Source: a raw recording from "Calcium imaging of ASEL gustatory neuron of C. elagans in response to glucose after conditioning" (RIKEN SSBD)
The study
Calcium is recorded in the taste neuron ASEL of adult C. elegans while glucose at the nose changes. The collection compares naive wild type, glucose-conditioned wild type and conditioned unc-13(e51), a synaptic-transmission mutant.

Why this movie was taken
It is one recording from the conditioned wild-type group. The worm was fed overnight on a NaCl-free plate with 100 mM glucose, then its head was held in a microfluidic device. ASEL expresses the FRET calcium indicator YC2.60. Three panels show the same field: CFP (left), YFP (middle; same grey scale, gamma 0.65) and YFP/CFP ratio (right), which rises with calcium, from blue (1.7 or less) through cyan, green and yellow to red (5.8 or more); brightness there follows total fluorescence. Glucose starts at 15 mM, drops to 0 at about frame 101 (55 s) and returns to 15 mM at about frame 201 (110 s); these switch frames are inferred from the protocol. 241 frames, about 0.548 s apart, about 132 s; 0.4 µm per pixel. Frames are aligned between channels, background-subtracted and smoothed, without motion, bleaching or bleed-through correction. Colour at dim edges or in autofluorescent tissue is not a calcium readout; movement and focus also change brightness.

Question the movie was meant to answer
Does the YFP/CFP ratio in ASEL change when glucose is removed or returned in a conditioned wild-type worm, and if so, when and in which direction?

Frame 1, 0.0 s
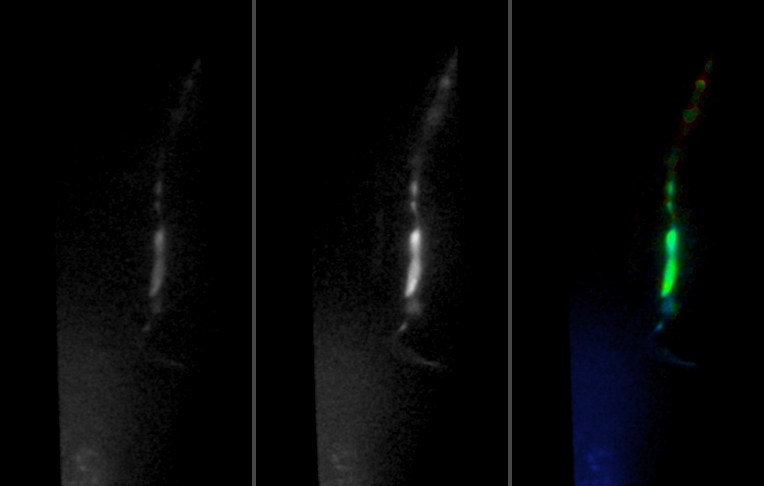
ASEL is the left member of the ASE taste-neuron pair. Its ciliated dendrite samples chemicals at the nose, its cell body lies near the nerve ring, and its axon signals there to interneurons that steer the worm. In salt sensing, ASEL is known as an ON cell: rising NaCl activates receptor guanylyl cyclases, cGMP opens TAX-2/TAX-4 channels, and depolarisation lets calcium in. Whether glucose engages the same pathway, directly or through synaptic input, cannot be assumed. This recording asks whether, after overnight feeding with glucose, its removal or return alters ASEL calcium. YC2.60 reports this because calcium binding brings CFP and YFP together, increasing energy transfer and the ratio.

At the start, the neuron is in 15 mM glucose. The brightest, elongated structure is probably the cell body, with a thin, beaded dendrite running toward the nose; the faint curved process behind may be axon. The probable soma gives a fairly uniform, mid-scale ratio, with YFP well above CFP, so this is the starting reference, though one frame cannot show whether calcium is steady. Mixed ratios along the dim dendrite are unreliable, and the diffuse low-ratio glow in posterior tissue is probably autofluorescence.

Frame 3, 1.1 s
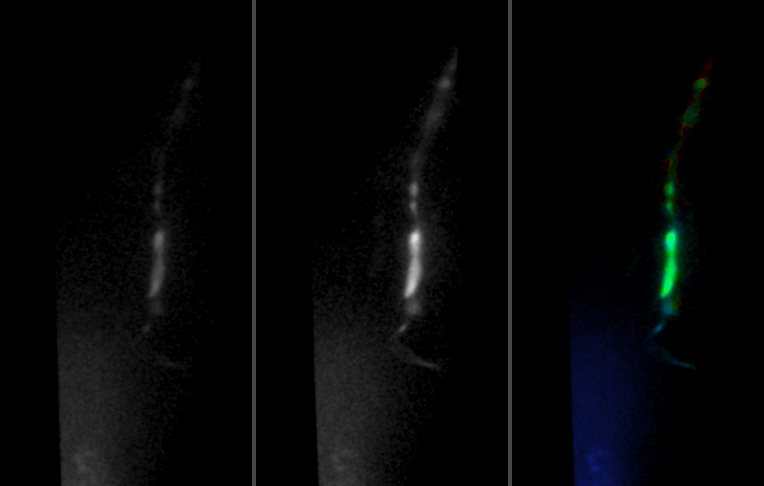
ASEL stays close to its starting calcium level in constant 15 mM glucose, as expected with more than 50 s left before the inferred removal. The probable soma keeps a mid-scale YFP/CFP ratio along its length. If anything, the ratio slips very slightly after the first frame, but by no more than frame-to-frame variation, so it is not a calcium event. If the slip continues, a slow fall in resting calcium or faster bleaching of YFP than CFP could both explain it, so this baseline must be followed before the glucose switch is judged.

The dim dendrite and probable axon vary more, and the process just behind the soma reads at most slightly higher. With so few photons there, this is probably noise rather than local calcium entry. The neuron also holds its position and shape, so movement is not disturbing the soma reading so far.

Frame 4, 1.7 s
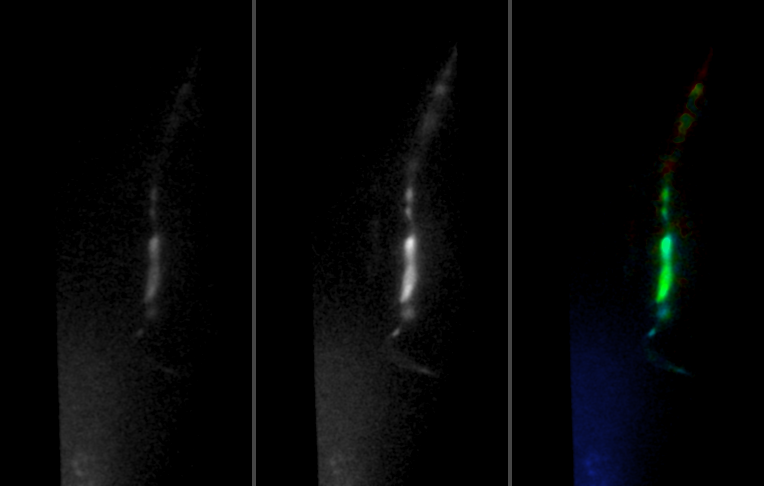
The head tissue carrying ASEL moves slightly while glucose is still constant. The probable soma, dendrite beads and axon-like process all shift backward and a little sideways, by about a tenth of the soma's length. A small contraction of head or body-wall muscle against the device, or pharyngeal movement, is the probable cause, so the neuron no longer holds position as it did in the last note.

With this shift, the rear of the soma reads slightly higher in YFP/CFP, while the front barely changes. This does not continue the slight downward slip noted earlier, and argues against reading it as steady bleaching or a falling resting calcium. In the rear, YFP brightens by about 3% while CFP stays level, which fits a small spontaneous calcium rise at least as well as a focus change, which would move both channels together. One step hardly larger than frame-to-frame variation cannot settle it. The more mixed, higher-reading patches along the dim distal dendrite are too weak in CFP to show calcium entry. The soma remains mid-scale overall, so its baseline is roughly unchanged.

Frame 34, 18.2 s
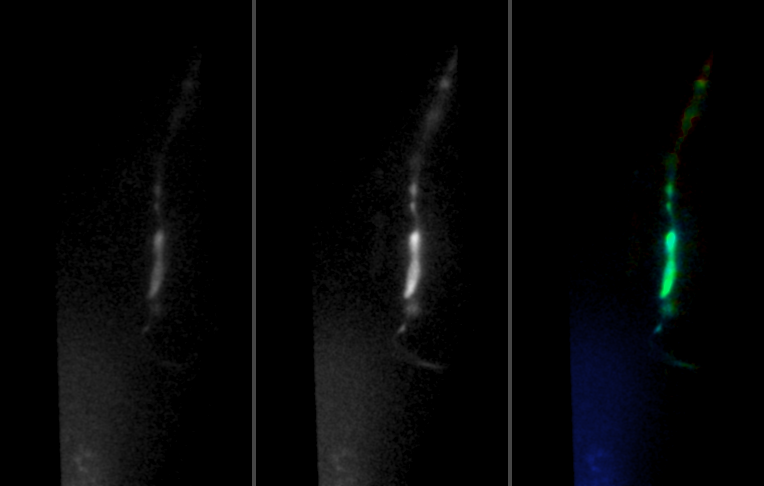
ASEL's calcium swings up and down several times in constant 15 mM glucose, with no sustained rise or fall over these 16 s. The probable soma's YFP/CFP ratio peaks at about 3.7 near 2.2 and 6.0 s, dips to about 3.15 near 4.4 s and again from 8 to 9 s, then holds near 3.3-3.5. Its largest swing reaches about 3.8 near 16 s and is over by 18.2 s, when the ratio reads about 3.3. The slightly higher rear reading at 1.7 s was therefore the start of one of these brief swings.

The dendrite beads nearest the soma swing with it, and CFP dims as YFP brightens, as changing FRET predicts and a focus change would not. The neuron also hardly moves during the swing at 16 s. Fluctuating membrane potential, arising in ASEL or from synaptic input, probably raises calcium entry for a second or two before extrusion catches up. A glucose response will have to exceed this spread of about 3.1 to 3.8 and last longer than these swings.

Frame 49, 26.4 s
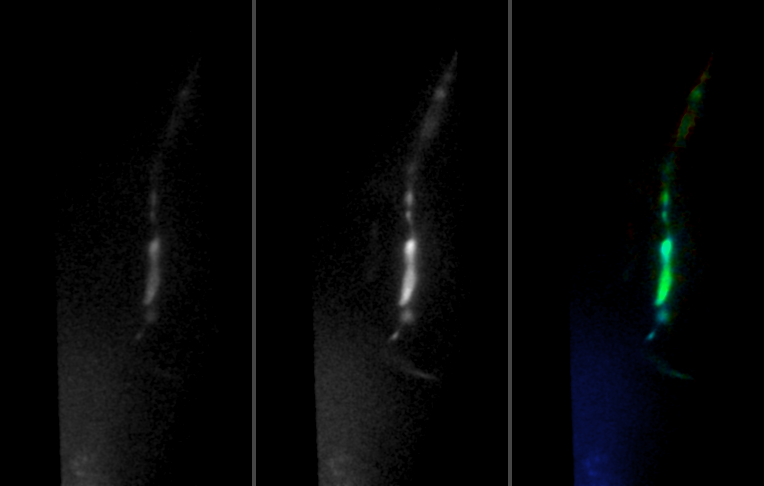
ASEL's calcium signal dips and recovers while glucose is still constant, so any change here is spontaneous and not a response to removal. The probable soma's YFP/CFP ratio falls in steps to a low near 22 s. By 23.6 s it has rebounded above its 18.2 s level, then it eases back and ends close to where it began, with the front still reading a little lower than the rear.

The nearest dendrite beads and the process just behind the soma broadly follow the dip and rebound. A shared change fits a brief fall in calcium throughout the cell, perhaps from fluctuating membrane potential or synaptic input. CFP rises as YFP falls in the dip, and both reverse in the rebound, so a focus or overall intensity change explains it poorly. Movement also fails: the head jerks toward the nose and back between about 18.7 and 21 s without a matching ratio swing, and the neuron hardly shifts during the rebound. A glucose response must therefore stand out from swings like this one.

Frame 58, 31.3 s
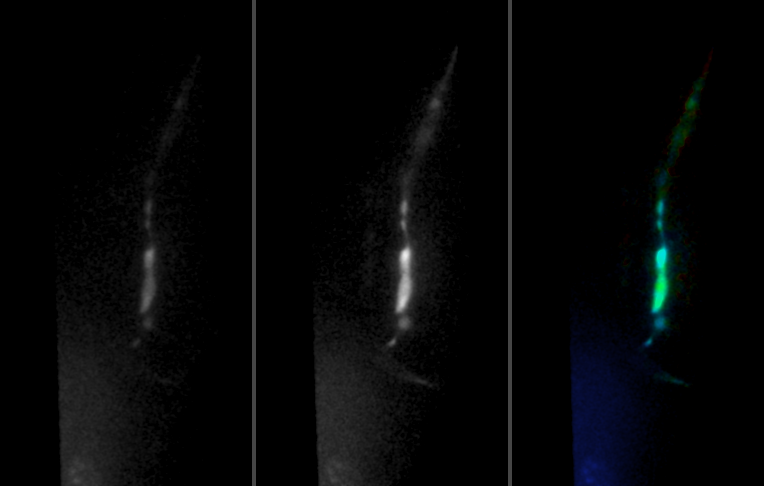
ASEL goes through another reversible dip in constant 15 mM glucose, over 20 s before the inferred removal, so glucose withdrawal is not the cause. The probable soma's YFP/CFP ratio falls along its whole length over about 3 s to a low of about 2.65 near 29.7 s, the deepest so far. It then climbs back faster, within about 1.6 s, but ends short of its 26.4 s level. The rear recovers further than the front, which was already the lower end.

The nearer dendrite beads and the process behind the soma fall and partly recover too. This fits a cell-wide drop in calcium, probably because entry briefly falls behind extrusion as membrane potential or synaptic input fluctuates. The neuron hardly moves during the fall, so displacement explains that phase poorly. The recovery coincides with a small backward shift, but CFP dims while YFP brightens, so FRET rather than focus accounts for it. Recovery also argues against bleaching. Dips recur through this baseline, but irregularly, so they do not make a rhythm.

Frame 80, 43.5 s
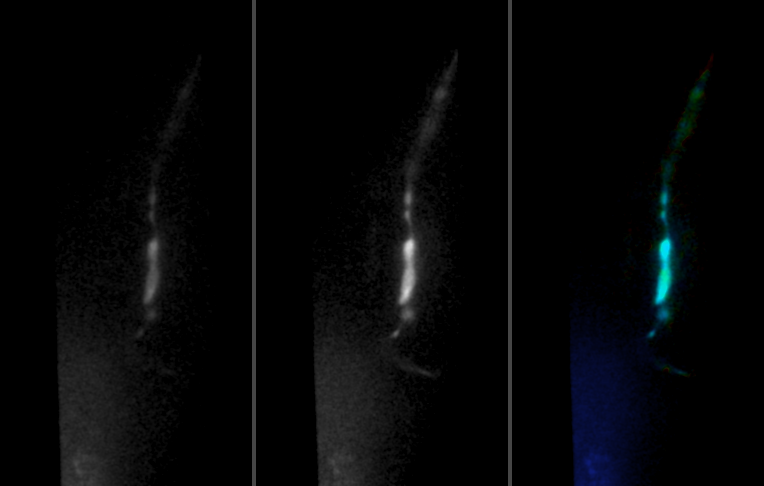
ASEL's calcium probably rises and falls spontaneously, since the swing ends over 11 s before the inferred glucose removal. The probable soma's YFP/CFP ratio climbs by 33.5 s, stays raised to about 37.4 s, begins falling by 39.6 s and drops quickly by 41.2 s. At 43.5 s it is nearly uniform and below its 31.3 s level, the earlier front-rear difference having largely gone.

The nearest dendrite beads follow the swing, and the process behind the soma does so more weakly, while the posterior autofluorescence stays low. CFP looks dimmer near the peak while YFP stays bright, which fits increased FRET better than a general brightness change. The neuron drifts toward the nose mainly during the rise and hardly moves during the fall, so displacement poorly explains the drop. A shared change in membrane potential could briefly raise calcium entry, with pumps then clearing it, but whether this starts in ASEL or through synaptic input is unknown. The resting cell is not steady, so a ratio change after removal must be judged against this larger swing.

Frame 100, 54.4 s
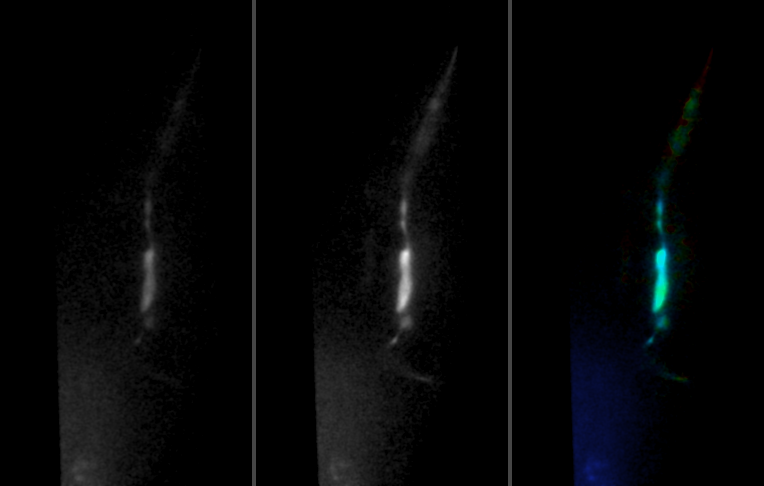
ASEL's calcium probably keeps fluctuating up to the last moment before the inferred removal, so this worm has no flat pre-stimulus baseline. The probable soma's YFP/CFP ratio slips by 45.1 s, partly recovers by 47.3 s and falls again by 49.0 s. It then climbs to a peak near 51 s and eases back by 52.8 s, ending at 54.4 s a little above its 43.5 s level. The rear reads higher than the front again, most clearly at the peak. These swings ride on a lower level, about 2.95, than the 3.4 of the first seconds, so resting calcium has probably drifted down.

The nearest dendrite beads and, more weakly, the process behind the soma join the rise, while posterior autofluorescence stays low. The neuron hardly moves between 49.0 and 50.6 s, and CFP dims by about a tenth as YFP brightens, so neither displacement nor focus explains it well. A brief depolarisation letting calcium into the whole cell would fit, with extrusion or buffering then lowering it. The rear's stronger signal could reflect local entry or uneven focus. The neuron shifts backward by 54.4 s without a comparable rise. A removal response must outlast these swings, which reverse within seconds.

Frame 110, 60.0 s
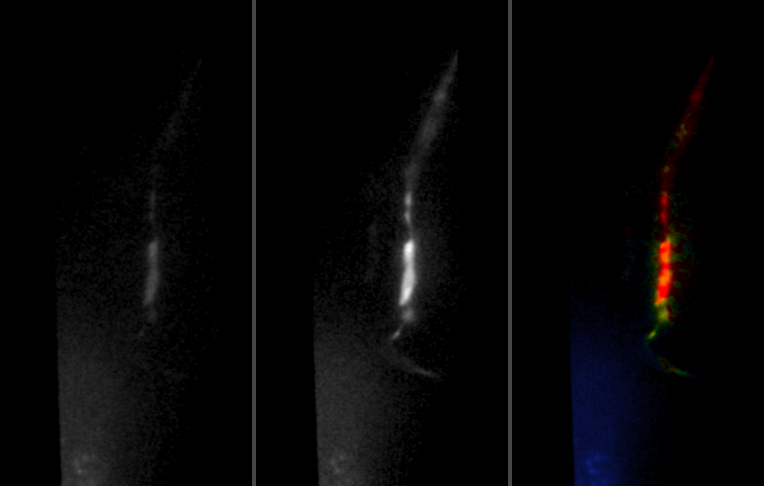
ASEL responds to the inferred glucose removal with a large calcium rise, the opposite direction to its known ON response to rising NaCl; in other work a fall in NaCl from 50 to 0 mM left ASEL silent (PMC6333676). The probable soma's YFP/CFP ratio is already clearly up by 55.5 s, climbs steeply to 57.2 s, then rises more slowly and at 60.0 s is near the top of the scale, about 5.7 against 2.95 just before removal, far beyond and longer than the earlier spontaneous swings. CFP dims by more than a third while YFP brightens by nearly a fifth, as increased FRET predicts. Posterior autofluorescence stays low, and the small drift toward the nose cannot explain so large a change.

The nearer dendrite beads rise together with the soma, and the process behind it rises less, so the initiation site is unresolved. Depolarisation probably opens voltage-gated calcium channels throughout the cell, and continued entry would sustain the plateau; in ASEL the L-type channel EGL-19 carries salt-evoked depolarisation from cilium to soma (PMC6401061). The indicator may compress further increase. Glucose sensing, synaptic input, or an osmotic or flow change at the switch could trigger it; chance coincidence with a spontaneous event now seems unlikely.

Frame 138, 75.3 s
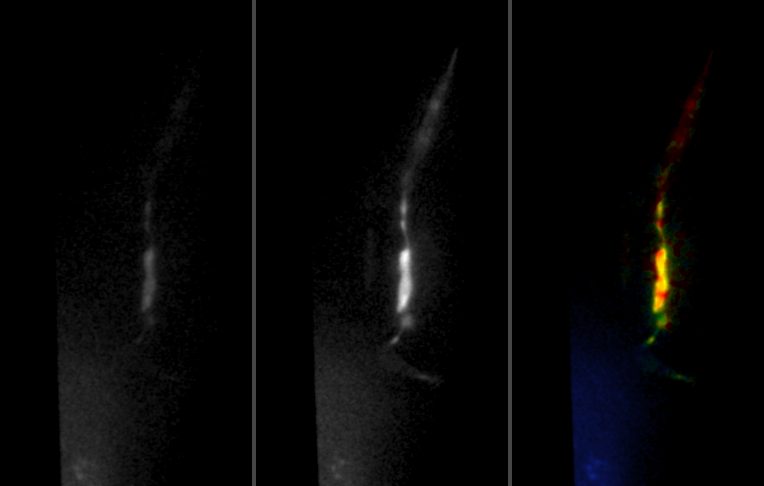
ASEL's calcium passes its peak and settles to a lower but still strongly raised level while glucose stays absent, so the removal response is sustained with partial decay. The probable soma's YFP/CFP ratio has a broad maximum from about 59 to 63 s, highest near 61.5 s at about 5.8. Much of the soma then touches the display ceiling, but CFP and YFP themselves level off there, so the display hides little; the indicator's own compression may hide more. The ratio falls fairly quickly by 67.6 s, then wavers, with a partial rebound near 73 s, and at 75.3 s keeps about three quarters of the rise. Staying high for about 20 s strengthens the case against a chance spontaneous event.

The nearest dendrite beads decline too, and CFP brightens slightly, as less FRET predicts. Most of the fall precedes the larger backward drift, so movement explains it poorly, and the rebound argues against bleaching alone. Extrusion is probably catching up as calcium channels inactivate or the drive weakens, while continued entry holds the plateau. Whether that reflects sensory adaptation or changing synaptic input cannot be told here.

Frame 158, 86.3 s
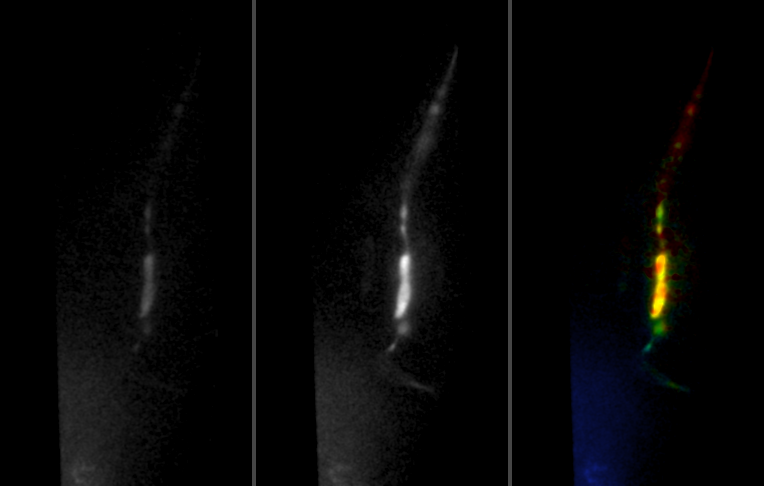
ASEL keeps its calcium strongly raised about 30 s after the inferred glucose removal, so the response has settled into a wavering plateau. The probable soma's YFP/CFP ratio eases by 77.0 s, rises modestly around 79-81 s, drops by 82.5 s and partly recovers by 84.7 s, ending only a little below its 75.3 s level. The early fast decay has therefore nearly stopped, probably because continued calcium entry almost balances extrusion. What maintains that entry, lasting sensory drive or synaptic input, remains unresolved.

The wavering could be small calcium fluctuations on this plateau, but the neuron shifts toward the nose at the higher readings and backward at the drop, so focus may contribute. The recovery by 84.7 s comes with little further movement, so position does not explain everything. The dendrite beads and the process behind the soma end lower, which may mean calcium is clearing sooner there. However, both are dim, and the process has moved backward toward the low-ratio autofluorescent tissue, which could dilute its signal.

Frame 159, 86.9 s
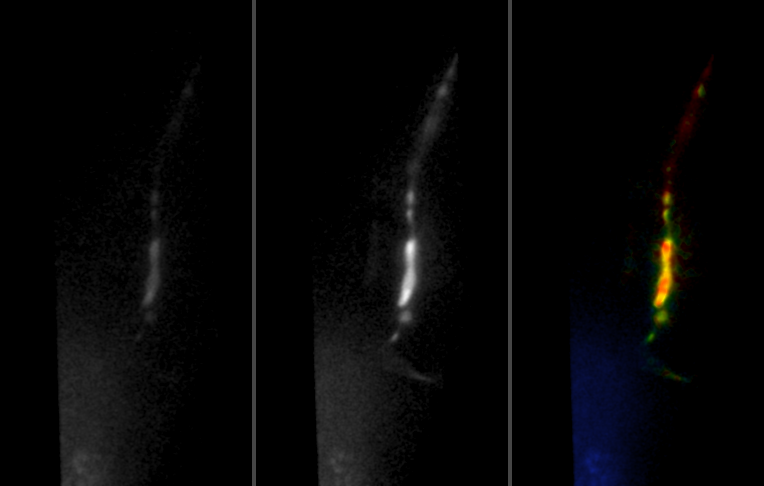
ASEL's calcium stays on its raised plateau without glucose. The probable soma's YFP/CFP ratio edges up at its front and in its rear half, but this one-frame step is no larger than the plateau's earlier wavering. The head tissue lurches toward the nose at the same moment, carrying soma, dendrite beads and posterior autofluorescence forward by about a fifth of the soma's length. A bright bead far along the dendrite advances with them, so the whole neuron slides forward together, probably as body-wall muscle pushes the head against the device. The dendrite's apparent tip stays put only because the dendrite leaves the imaged field there.

The nearest dendrite beads read slightly higher, and the process behind the soma recovers more clearly. A brief shared calcium rise is possible, but higher readings again accompany a forward shift, which favours focus or background. The process recovering as it moves away from the low-ratio tissue also supports dilution over faster calcium clearance as the reason it read low at 86.3 s.

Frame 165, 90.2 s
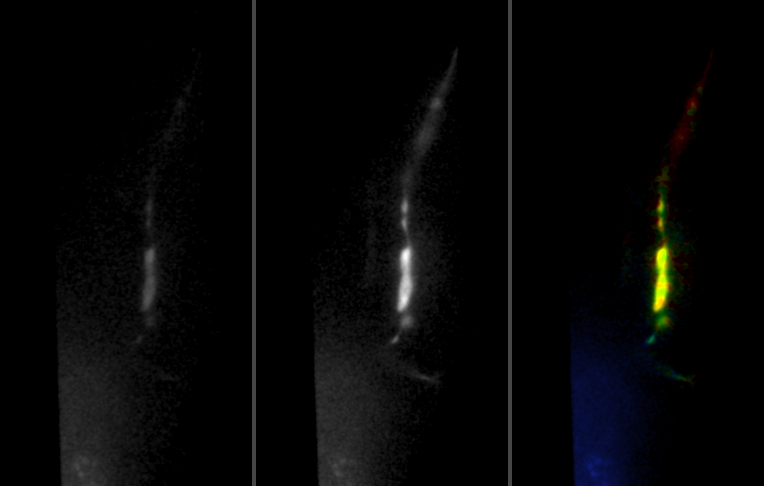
ASEL's calcium probably steps down within its raised plateau while glucose is still absent. The probable soma's YFP/CFP ratio stays high and patchy to about 88.5 s, then falls along its length by 89.7 s and levels off by 90.2 s near 4.7. The neuron keeps about two thirds of the removal rise and remains well above its pre-removal range, so the removal response is weakening but has not ended. The reading at 86.9 s was hardly above its neighbours and does not stand out as an event of its own.

The nearest dendrite beads drop at about the same time as the soma, and the process behind it ends lower, which fits extrusion briefly outpacing calcium entry throughout the cell. The soma also slides backward from 88.0 to 89.7 s, again pairing lower readings with backward movement, so focus may exaggerate the fall. The distal dendrite slides back with the soma, so the head moves as a unit. With glucose return inferred about 20 s away, this decline is not a response to it.

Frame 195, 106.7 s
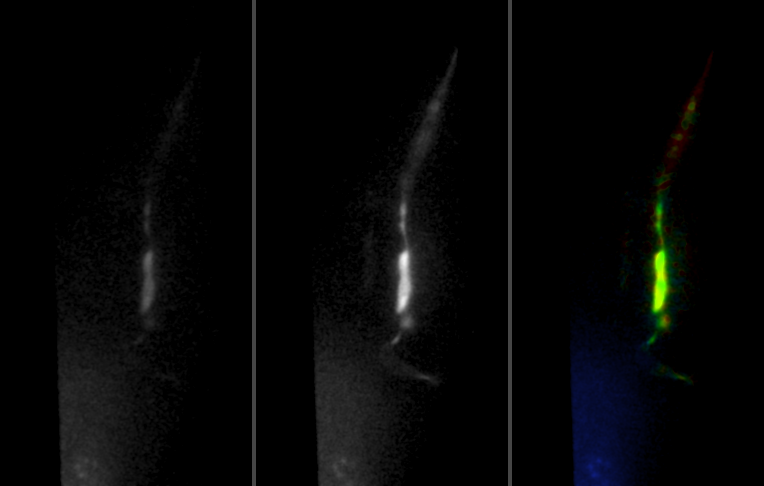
ASEL's calcium declines further while glucose is still absent, so part of the removal response fades before glucose return, inferred about 3 s ahead. First, the probable soma's YFP/CFP ratio climbs back by 93.0 s and stays raised, reaching about 5.1 near 97 s, so the drop at 90.2 s was a reversible dip. The ratio then falls along the whole soma to about 4.3 by 101.2 s and a low of about 4.15 near 102 s. It partly recovers and holds near 4.4-4.5 to 106.7 s. That is still above every pre-removal reading, none of which passed 3.9, so roughly half of the rise persists.

The nearest dendrite beads end lower too, though they did not clearly share the rebound at 93.0 s. The soma barely moves during the main fall, and its later backward shift brings no further clear drop, so movement explains this poorly. Calcium entry has probably weakened through fading sensory drive, channel inactivation or reduced synaptic input, but the partial recovery suggests that some drive still holds the cell depolarised. Any effect of glucose return must be judged from this lowered but still raised level.

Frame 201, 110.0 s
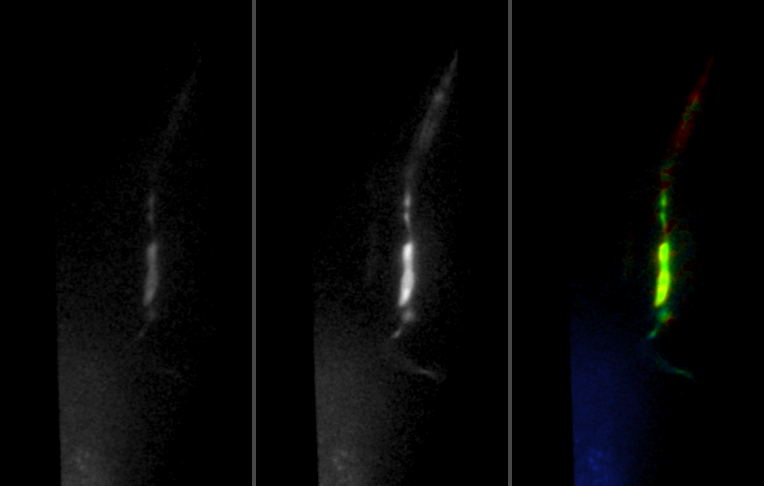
ASEL's calcium probably makes one more brief swing in the last seconds without glucose, rather than falling steadily to rest. The probable soma's YFP/CFP ratio rises along its length within about 1 s to a peak near 107.8 s. It then falls more slowly, wavers around 109.5 s and ends at 110.0 s close to its 106.7 s level. The nearest dendrite beads broadly follow, but the process behind the soma ends lower and does not clearly share the peak.

Forward movement accompanies the rise, so focus may contribute. The ratio then falls although the soma stays forward, about a tenth of its length nearer the nose, so position alone cannot explain the swing. A short pulse of calcium entry followed by extrusion would fit, much like the spontaneous swings before removal.

The rise precedes the inferred glucose return at about 110 s, so it is not a response to return. A fall after this point must outlast such swings before it can be credited to returning glucose.

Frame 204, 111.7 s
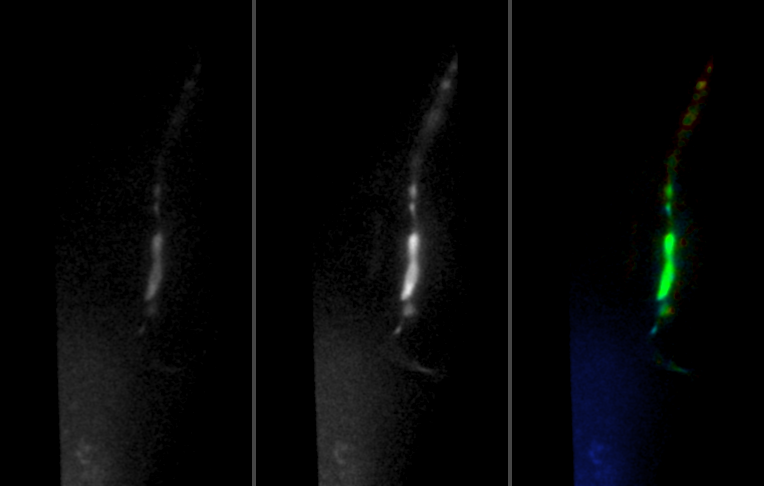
ASEL's calcium probably falls as glucose is inferred to return, the reverse of its rise on removal. The probable soma's YFP/CFP ratio drops along its whole length, slightly by 110.5 s and more clearly through 111.1 and 111.7 s, with no rebound yet. It ends at about 3.6, back inside the upper pre-removal range. The nearest dendrite beads and the process behind the soma fall too, so the change appears cell-wide, and CFP brightens as YFP dims, as lower FRET predicts.

The neuron creeps toward the nose by about a tenth of the soma's length, yet forward shifts earlier tended to accompany higher readings, so movement explains this fall poorly. Returning glucose could remove a depolarising drive, directly or through synaptic input, letting pumps clear calcium faster than it enters. Calcium was already declining from the 107.8 s peak, and the switch time is inferred. However, the ratio falls by about 0.7 in 1.6 s, more than in any earlier stretch that long, which favours a response to return over the tail of a spontaneous swing. A lasting drop below the last glucose-free level would confirm it.

